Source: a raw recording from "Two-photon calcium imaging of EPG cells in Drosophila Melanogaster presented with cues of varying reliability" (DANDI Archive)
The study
The authors image EPG head-direction (compass) neurons in head-fixed Drosophila walking on an air-supported ball, with a visual stripe and/or wind as direction cues. It asks how cue reliability shapes the head-direction signal and how cues are combined and learned.

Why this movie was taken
One recording of many across flies and cue blocks; here a bright stripe is the only cue, in closed loop (it moves with the fly's turns), after a block pairing stripe and wind. Adult female, fly 42, 60D05/GCaMP7f; GCaMP7f brightens with calcium. The protocerebral bridge runs across the frame; each half maps the full circle of directions. Top: fluorescence, mean of 12 planes. Bottom: rise above each pixel's 20th percentile, smoothed; leftover brain movement also shows. Clip 0-59.47 s, 183 frames, about 0.33 s apart (3 volumes averaged), motion-corrected in plane, rotated, possibly mirrored; scale not recorded. It was the most-turning of three random stretches. Heading on the ball (cumulative degrees, sampled every 1.5 s): 0 until 4.5 s; between -41 and 15 at 6-13.5 s; about 18 at 15-33 s; 11, -19, -37, 67, 101 at 34.5-40.5 s; about 100 until 57 s; 77 at 58.5 s.

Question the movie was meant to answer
Where along the bridge is EPG activity over time, and does it change when the fly turns?

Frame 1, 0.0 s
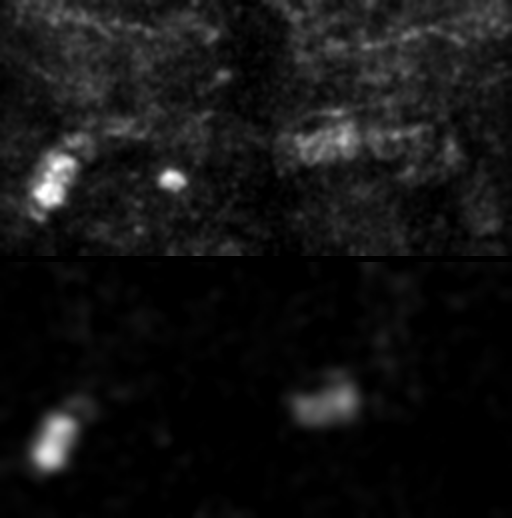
EPG neurons carry the fly's sense of direction. From other work, each has its dendrites in one wedge of the ellipsoid body and sends an axon to one glomerulus of the protocerebral bridge. Recurrent excitation and broad inhibition, partly through Δ7 neurons in the bridge, let only one group of neighbouring EPGs stay active. Because wedges project alternately to the two halves, that single bump appears twice here. Turning signals, carried by PEN neurons, push the bump around, while visual inputs tie it to landmarks such as the stripe. The experiment asks whether this activity follows the fly's turns with the stripe as its only cue.

At the start the network already holds one clear direction. GCaMP7f reports high calcium at the outer end of one bridge half and in the inner glomeruli of the other, with the glomeruli between them quiet. That pairing fits two copies of one bump, since both halves map the circle in the same order rather than as mirror images. The unequal brightness could reflect expression or depth as much as firing. The compact bright body below the bridge barely registers in the rise map, so its calcium signal is steady; it is probably a cell body or neurite bundle. The ball heading is constant at 0, so the network appears to be holding this direction without turning.

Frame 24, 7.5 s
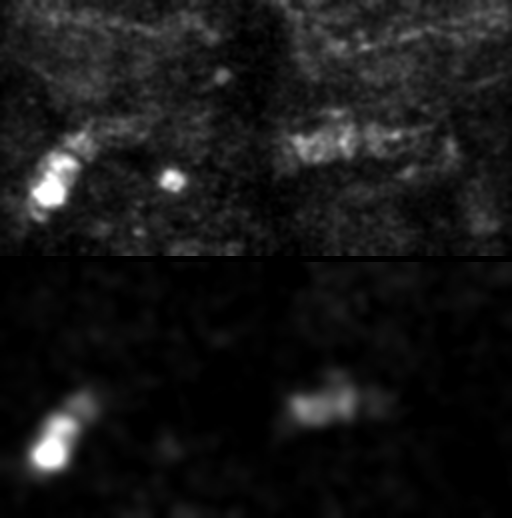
The EPG network held its direction while the fly was still, then was briefly pushed along the ring as the fly began to turn. Through 4.9 s, with ball heading at 0, the same glomeruli stayed active in both halves, as expected if recurrent excitation and a stationary stripe hold the bump in place. By 5.9-6.2 s, as heading fell to -33, calcium rose in the next glomerulus inward in one half and the next outward in the other. Both copies thus extended the same way along the bridge, which supports the two-copies reading and argues against brain movement.

The original glomeruli stayed bright, so the bump widened more than it moved; a quick swing smeared by GCaMP7f's slow decay could look the same. By 7.5 s the added glomeruli were dimming and the outermost active one was brighter than at the start. PEN drive probably pushed the bump during the turn. No return turn explains its partial relaxation, because the samples still read -38 at 7.5 s; turning drive may simply have eased.

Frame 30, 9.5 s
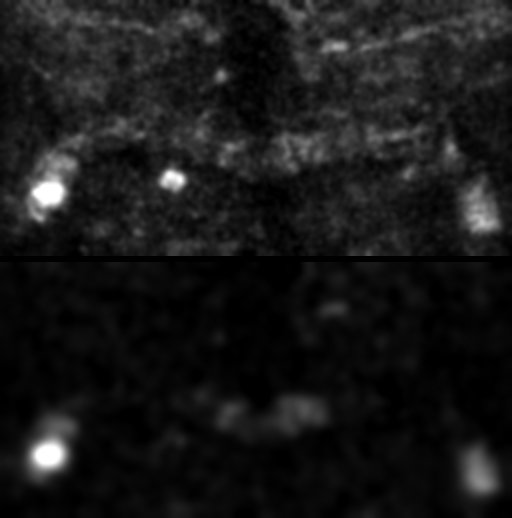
The EPG bump has now shifted in the opposite direction to its excursion at 6.2 s, and it is crossing the edge of the bridge map. The network mostly held until 8.8 s, while calcium faded in the glomeruli recruited by the earlier excursion. By 9.1 s activity in one half was moving toward the midline. By 9.5 s GCaMP7f had brightened abruptly at that half's outer end, and more weakly in the inner glomeruli of the other half, whose outermost glomerulus stays bright.

Each copy is thus leaving one end of its half and re-entering at the other, without crossing the quiet middle glomeruli. That is how a ring should look when laid out twice in a line, and it strengthens the two-copies reading. The bump now probably straddles the join, though slow indicator decay may exaggerate its width. Ball heading rises from -32 at 9 s to 15 at 10.5 s, whereas the earlier, opposite shift came as it fell, so the bump probably follows the turn. PEN drive or the moving stripe could cause this; the samples are too sparse to time it exactly.

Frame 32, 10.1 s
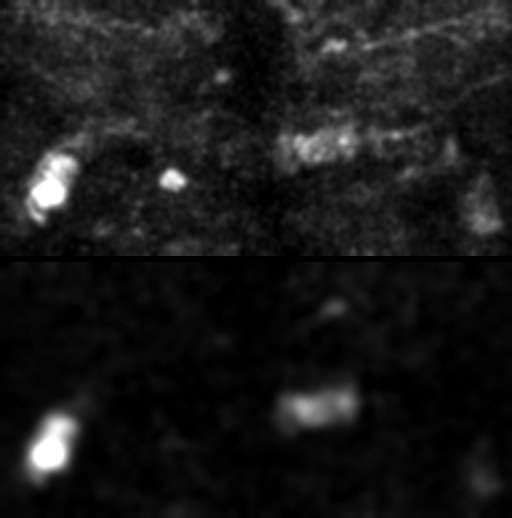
The EPG bump has slipped back off the edge of the map instead of completing its crossing. In the half whose outer end brightened abruptly at 9.5 s, that end has faded to a faint remnant and the inner glomeruli have brightened, extending one step outward. In the other half the glomeruli beside the midline have gone quiet, while calcium has spread from the bright outermost glomerulus into the next one inward. The return is graded, already partway along at 9.8 s.

Both copies thus reversed together within about two thirds of a second, which still fits one bump rocking over the join. EPGs on the far side lost calcium as those on the near side regained it, as expected if recurrent excitation rebuilds one flank while broad inhibition, probably through Δ7 neurons, silences the other. The remnant may be only slow indicator decay. Ball heading is higher overall at 10.5 s than at 9 s, so this brief reversal falls between samples, and whether PEN drive or the stripe's movement led it is unknown.

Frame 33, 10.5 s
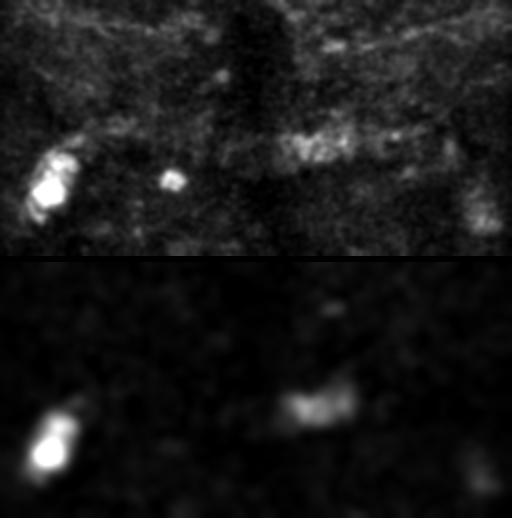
The EPG bump has paused after its return, at least for this third of a second. In both halves of the bridge the same glomeruli hold high calcium as at 10.1 s: the outer ones in one half and the inner ones in the other, with no new glomerulus recruited on either side. The inner group has dimmed slightly, mostly on its lateral side, but a change this small may be flicker. The brighter outer group is saturated, so a similar dip there would be hidden.

The fast rocking across the map's edge has therefore given way to a hold, probably because turning drive from PEN neurons eased and recurrent excitation is now sustaining the activity in place. The faint remnant in the opposite half's outermost glomerulus has not faded. That slightly weakens the idea that it is only indicator decay, and those EPGs may still be weakly active at the bump's flank across the join. One frame interval is too short to decide.

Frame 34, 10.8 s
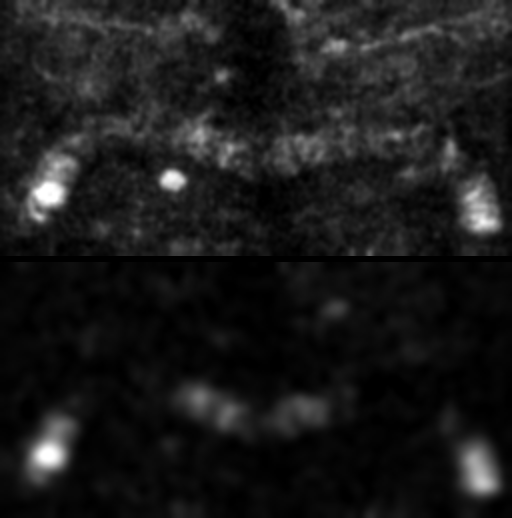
The EPG bump has swung across the edge of the map a second time, in the same direction as at 9.5 s, so the hold at 10.5 s was only a brief pause. Within a third of a second, two groups of EPGs gained calcium: the inner glomeruli of the half whose outer end had been brightest, and the outermost glomeruli of the other half. The formerly active groups dimmed in step. The outer group lost most on its inward side, and the inner group lost its lateral side, leaving weaker activity beside the midline.

The matched loss and gain at opposite ends of the two halves argue against brain movement and fit one ring shifting over the join. The bump looks broad because several glomeruli are active at once, probably from GCaMP7f's slow decay and averaging over volumes during a fast swing. Heading has risen from -32 at 9 s to 15 at 10.5 s, the direction that went with the first crossing. PEN drive, or the stripe moving with the fly, could cause this, though the samples cannot time it exactly.

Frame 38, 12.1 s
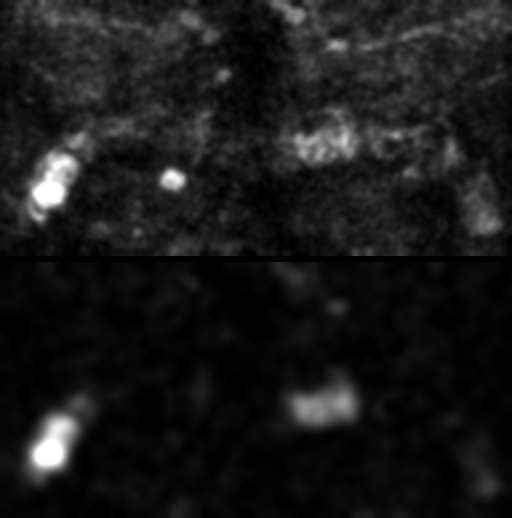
The EPG bump reached its furthest point beyond the map's edge and then swung back to the side it came from. By 11.1 s calcium had peaked in the outermost glomeruli of one half and the inner glomeruli of the other. Their partners dimmed but never went silent, so the bump probably turned around while still straddling the join. It stayed close to there through 11.4 s, then flipped fast: by 11.8 s the opposite pair dominated, and by 12.1 s each half holds essentially one compact group, its inner copy shifted away from the midline.

The apparent leap across the bridge is probably only a step of a wedge or two on the ring. The narrowing fits broad inhibition silencing the EPGs left behind once turning drive carries the bump back past the join. The outermost glomerulus fell from bright to faint within about 0.7 s, which limits how long indicator decay alone can sustain a remnant. Ball heading falls from 15 at 10.5 s to -16 at 12 s, so a return turn is the likely driver, although its timing between samples is unknown.

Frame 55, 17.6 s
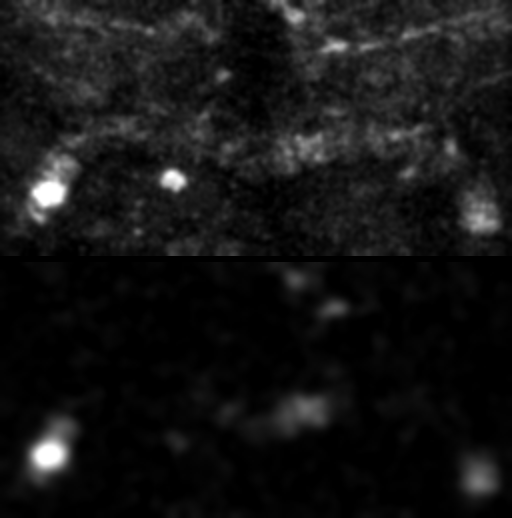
The EPG bump first followed a short turn away from the map's edge, then came back and now straddles the join. At 13.1-13.7 s, as ball heading reached -41, calcium rose in the third glomerulus from the brighter outer end and in the lateral neighbour of the inner copy, repeating the excursion of 6.2 s. Those glomeruli dimmed within a third of a second as heading rose toward 18 by 15 s. The outermost glomerulus of the opposite half rose from about 14.4 s, and its expected partner beside the midline shows only a faint rise by 17.6 s.

After 15 s the shift became slow. Calcium kept falling on the inward side of the outer group and on the lateral side of its inner copy, although heading stayed near 18. This may reflect settling onto the stripe, or drift as PEN drive eased. Both original groups also dimmed, perhaps because activity is now shared across the join or because the fly had stopped turning. Small spots above the bridge brightened too, so slight brain movement in depth may contribute.

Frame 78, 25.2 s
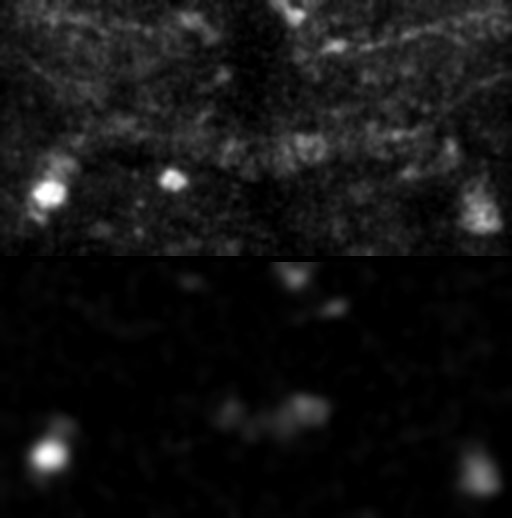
The EPG network settles, then holds one direction across the join of the map, while ball heading stays near 18. The same outermost glomeruli in both halves and the inner glomeruli beside the midline keep high calcium throughout, with no travelling activity. With the fly not turning and the stripe therefore still, recurrent excitation and steady visual input probably keep the bump in place, though these frames cannot separate the two.

The slow drift seen earlier finished by about 19-20 s. The glomerulus inward of the brighter outer one dimmed, and the opposite outermost glomerulus was strongest around 18-19 s. The midline partner that was only faint at 17.6 s is clearer by 19.0 s and persists, fluctuating, so the returning copy now appears at both expected places, supporting the straddling reading. Total bridge calcium also fell by about a third from 17.6 s to 20 s and then levelled off, as expected if EPG activity declines when turning stops. Spots outside the bridge also vary, so brain movement in depth may contribute.

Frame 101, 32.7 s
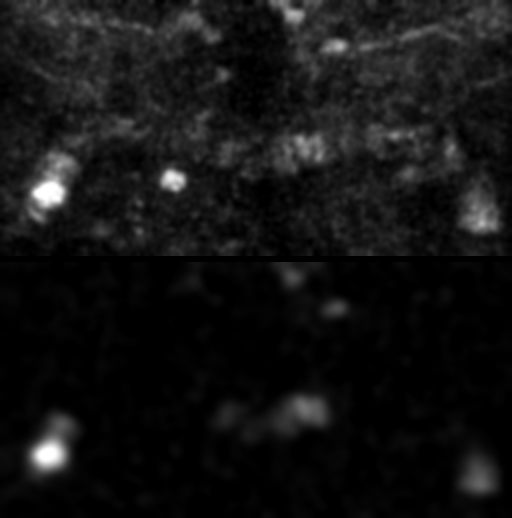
The EPG network keeps the same direction, but between about 28.8 and 31.4 s the bump probably crept slightly off the join, undoing part of the slow drift seen before 17.6 s. Calcium rose in the glomerulus just inward of the brightest outer group, most clearly by 30.1 s. Meanwhile the outermost glomerulus of the opposite half and its faint partner beside the midline both dimmed. Activity in the main inner group became more concentrated on its lateral side. The partner partly recovered by 32.7 s, so the shift is less than a full glomerulus and not settled.

Ball heading stays near 18, so this small shift came without any recorded net turn. It may be noise in the recurrent network, or a small turn missed by the sparse sampling; a still stripe would be expected to limit such wandering. Spots above the bridge also dimmed, so brain movement in depth may contribute, although it would not easily explain gain and loss at matching places in both halves.

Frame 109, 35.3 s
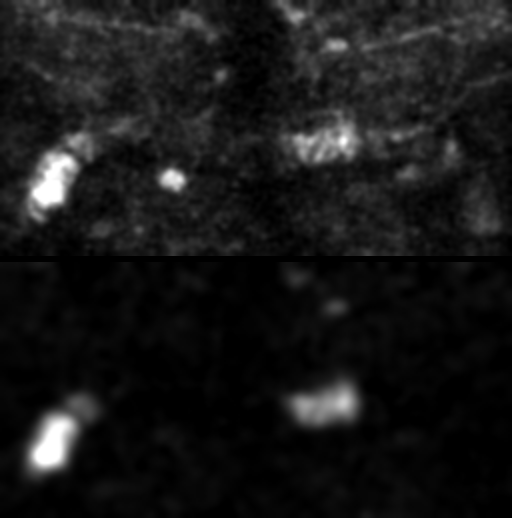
The EPG bump has left the join and is moving again as the fly starts to turn. The network mostly held through 34.3 s, with only the partner beside the midline fading. By 35.0 s calcium had jumped in the glomerulus just inward of the brightest outer one, with weaker activity one step beyond, and the inner copy had brightened and spread laterally. The opposite half's outermost glomerulus has nearly gone quiet. By 35.3 s the leading side is stronger in both halves, while the saturated outermost glomerulus stays bright, so the bump is extending as well as shifting.

Ball heading goes from about 18 at 33 s to 11 at 34.5 s and -19 at 36 s, so this shift, unlike the slow drifts, accompanies a recorded turn. It has the same direction as the shifts at 6 and 13.5 s, when heading also fell. PEN drive probably pushes it, though the moving stripe could contribute. Both copies also brightened; in other work EPG bump intensity rises with turning speed [PMC5440168]. A spot above the bridge dimmed, so the brain may have moved slightly, but that would not explain matched gains and losses in both halves.

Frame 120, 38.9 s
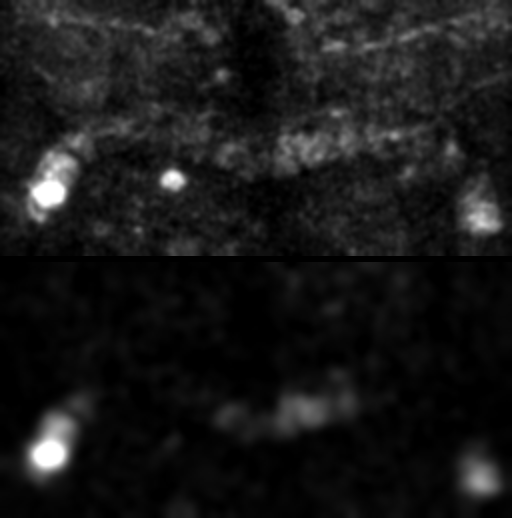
The EPG bump first followed the fly's turn away from the join, then reversed with the fly. As ball heading fell from -19 at 36 s to -37 at 37.5 s, calcium gradually rose in the third glomerulus from the outer end and faded in the outermost. By 37.6 s the inner copy had also gained weak activity on its lateral side. Heading then swung to 67 by 39 s. At 38.2 s the outermost glomerulus was brightening again, and by 38.9 s activity had appeared at the opposite half's outer end and beside the midline, while the lateral part of the inner copy dimmed.

Falling and rising heading thus go with opposite shifts, the clearest evidence so far that activity follows turning. PEN drive probably moves the bump, but in closed loop the stripe moves too, so the frames cannot separate them. The still-bright original outermost glomerulus suggests the bump is mid-crossing, or that GCaMP7f is lagging behind it.

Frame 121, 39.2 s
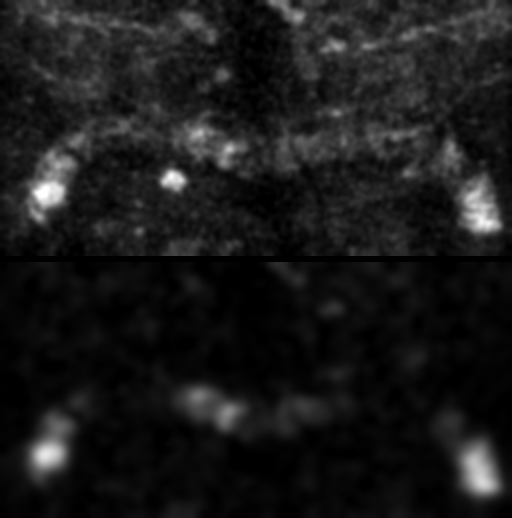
The EPG bump is now crossing the join quickly in the direction that accompanies rising heading. In a third of a second, calcium rose in the two glomeruli beside the midline in one half, the more lateral of which was quiet at 38.9 s. Their counterparts in the other half, the outermost glomerulus and weakly the next inward, rose too. The old outer group dimmed but is still bright, while its inner copy faded to a weak remnant.

This supports the mid-crossing reading at 38.9 s. Both ends of the ring probably look active because GCaMP7f decays slowly and volumes are averaged, so the firing bump may already be further on than the map suggests. Ball heading is 67 at 39 s and 101 at 40.5 s, so the fly is probably still turning. PEN drive is the likely push, with the moving stripe possibly helping. The matched gains and losses in both halves argue against brain movement.

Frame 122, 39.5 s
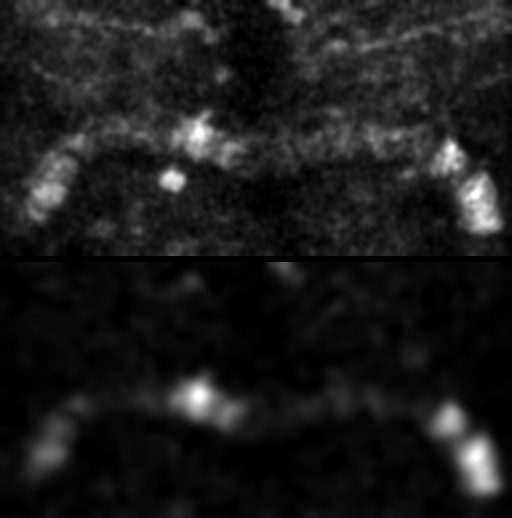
The EPG bump has now largely cleared the join and is still advancing in the direction that accompanies rising heading. In one half, the second glomerulus from the midline has overtaken its neighbour to become the brightest there. In the other half its counterpart, one step inward from the outermost glomerulus, rose from weak to strong calcium in the same third of a second. The old outer group has dimmed sharply, and its inner copy beside the midline is nearly gone.

This bears out the suspicion at 39.2 s that firing was already ahead of the map. The old outer group's fading glow is probably mostly GCaMP7f decay after broad inhibition silenced those EPGs, while recurrent excitation builds the new group. The outermost glomerulus behind the leading edge remains bright, so the bump may span both positions, or the indicator may still be lagging. Ball heading is 67 at 39 s and 101 at 40.5 s, so PEN turning drive probably continues, with the stripe's movement possibly contributing.

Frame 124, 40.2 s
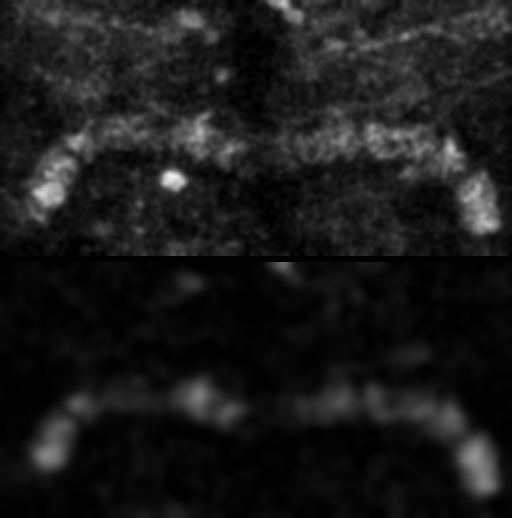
The EPG network has lost its single sharp bump: calcium is now lower at its peaks and spread over most of the bridge. In the half where the second glomerulus from the midline led at 39.5 s, that glomerulus dimmed steeply by 39.9 s and further by 40.2 s. Its counterpart group at the other half's outer end dimmed too, while the quiet glomeruli between that end and the midline gained weak calcium, first the medial and then the more lateral ones.

The old outer group also rebrightened by 39.9 s, so its glow at 39.5 s was not only GCaMP7f decay, as I had suggested. The bump may be weakening after the fast turn, with inhibition briefly failing to suppress competing EPGs, or a rapid swing may be smeared by volume averaging. Recorded heading changes only from 67 to 101 between 39 and 40.5 s, so a full sweep of the ring would not be expected. The cell-body-like structure stayed bright, arguing against a general signal loss.

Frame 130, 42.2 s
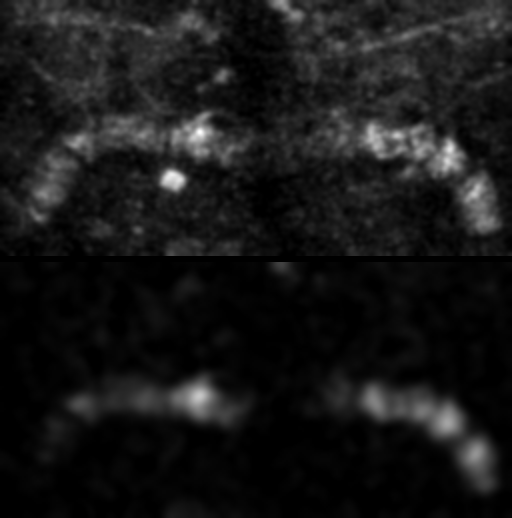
The EPG network is resolving its spread-out state in favour of one broad group, the one the turn recruited. The pair that was active before the turn, the outer glomeruli of the half above the cell-body-like structure and the inner ones of the other half, loses calcium over about two seconds and is nearly silent by 42.2 s. Meanwhile the second glomerulus from the midline in the first half brightens by 40.5 s and stays high, with weaker activity spreading lateral to it. The middle-to-outer glomeruli of the other half strengthen in parallel.

Gain and loss again match between the halves, so this is probably one ring-wide change. The glomeruli nearest the join, beside the midline in the first half and at the far outer end of the other, also weaken. The bump's centre thus extends slightly further in the direction that accompanies rising heading. Ball heading is already steady near 100 from 40.5 s, so broad inhibition suppressing the old group, perhaps with stripe input favouring the new one, is a likelier cause than continued PEN drive. The persistent spread makes brief smearing at 40.2 s less likely.

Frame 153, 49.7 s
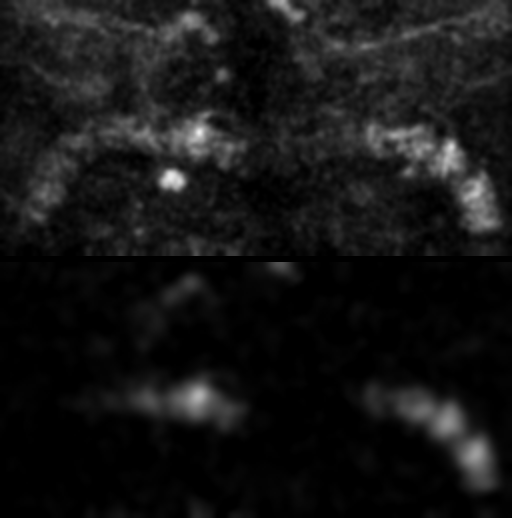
The EPG network is settling into a single, narrower bump and holding it while ball heading stays near 100. The same peaks persist throughout: the second glomerulus from the midline in the half above the cell-body-like structure, and the outer glomeruli of the other half. Calcium drains slowly from one flank only. The weakly active middle glomerulus nearest the midline in the second half goes quiet by about 45 s and its lateral neighbour dims, while the matching lateral activity in the first half is almost gone by 48.4 s.

This matched trimming fits broad inhibition, probably through Δ7 neurons, gradually silencing the bump's weaker side while recurrent excitation and a stationary stripe sustain the rest. It moves the bump's centre slightly back toward the join without any recorded turn. Total bridge calcium also falls by roughly a third, perhaps because the fly is still. A spot above the bridge brightened, so slight depth movement may contribute.

The bump lies on the far side of the join from where it was at 35-38 s, about three to four glomeruli further round the ring. Heading rose from -37 to 100 over the turn, so the bump broadly stayed where the turn carried it.

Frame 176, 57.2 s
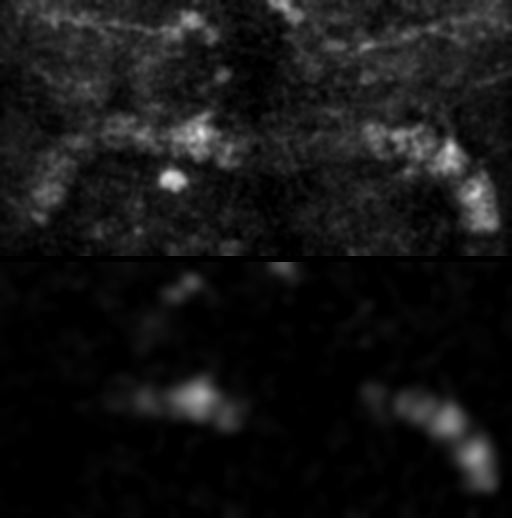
The EPG network keeps holding one direction for another seven and a half seconds, while ball heading stays near 100. The same groups stay active in both halves: the second glomerulus from the midline above the cell-body-like structure, with weaker neighbours, and the outer glomeruli of the other half. No peak travels. With the fly not turning, recurrent excitation and a still stripe are probably enough to hold the bump, as before 33 s.

The narrowing described at 49.7 s has mostly stalled. The weak flank of each copy fluctuates, dimming at about 51-53.5 s and partly returning from about 54 s, while the glomeruli silenced earlier stay quiet. The bump still spans several glomeruli, wider than during the first hold, perhaps because inhibition is only just outweighing their input.

The long hold makes the position reached by the turn look stable rather than transient. The bump shifted in the direction that accompanies rising heading and then stayed, so nothing here suggests that its offset from heading was lost.

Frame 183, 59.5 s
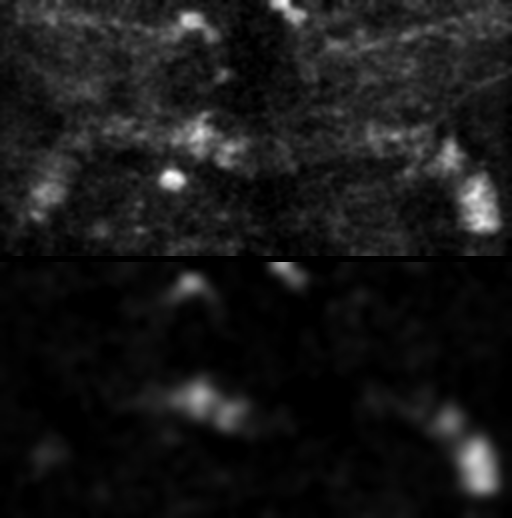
The EPG bump leaves its long hold and moves back toward the join of the map as the fly starts turning again. Until 58.2 s both copies stayed broad. By 58.8 s calcium had risen sharply in the outermost glomerulus of the brighter half and fallen in those inward of it. In the other half the glomerulus beside the midline strengthened while the lateral flank dimmed. By 59.5 s the bump is more compact, with only a faint rise at the opposite outer end, so it has reached the join but barely crossed it.

Renewed PEN drive and broad inhibition probably moved and sharpened it, with the moving stripe possibly helping. Ball heading fell from 98 at 57 s to 77 at 58.5 s, and the bump moved along the ring in the same direction as at 35-38 s, when heading also fell. Both turns therefore fit one rule: falling heading shifts the bump one way and rising heading the other. Spots above the bridge also brightened, but matched changes in both halves argue against depth movement alone.

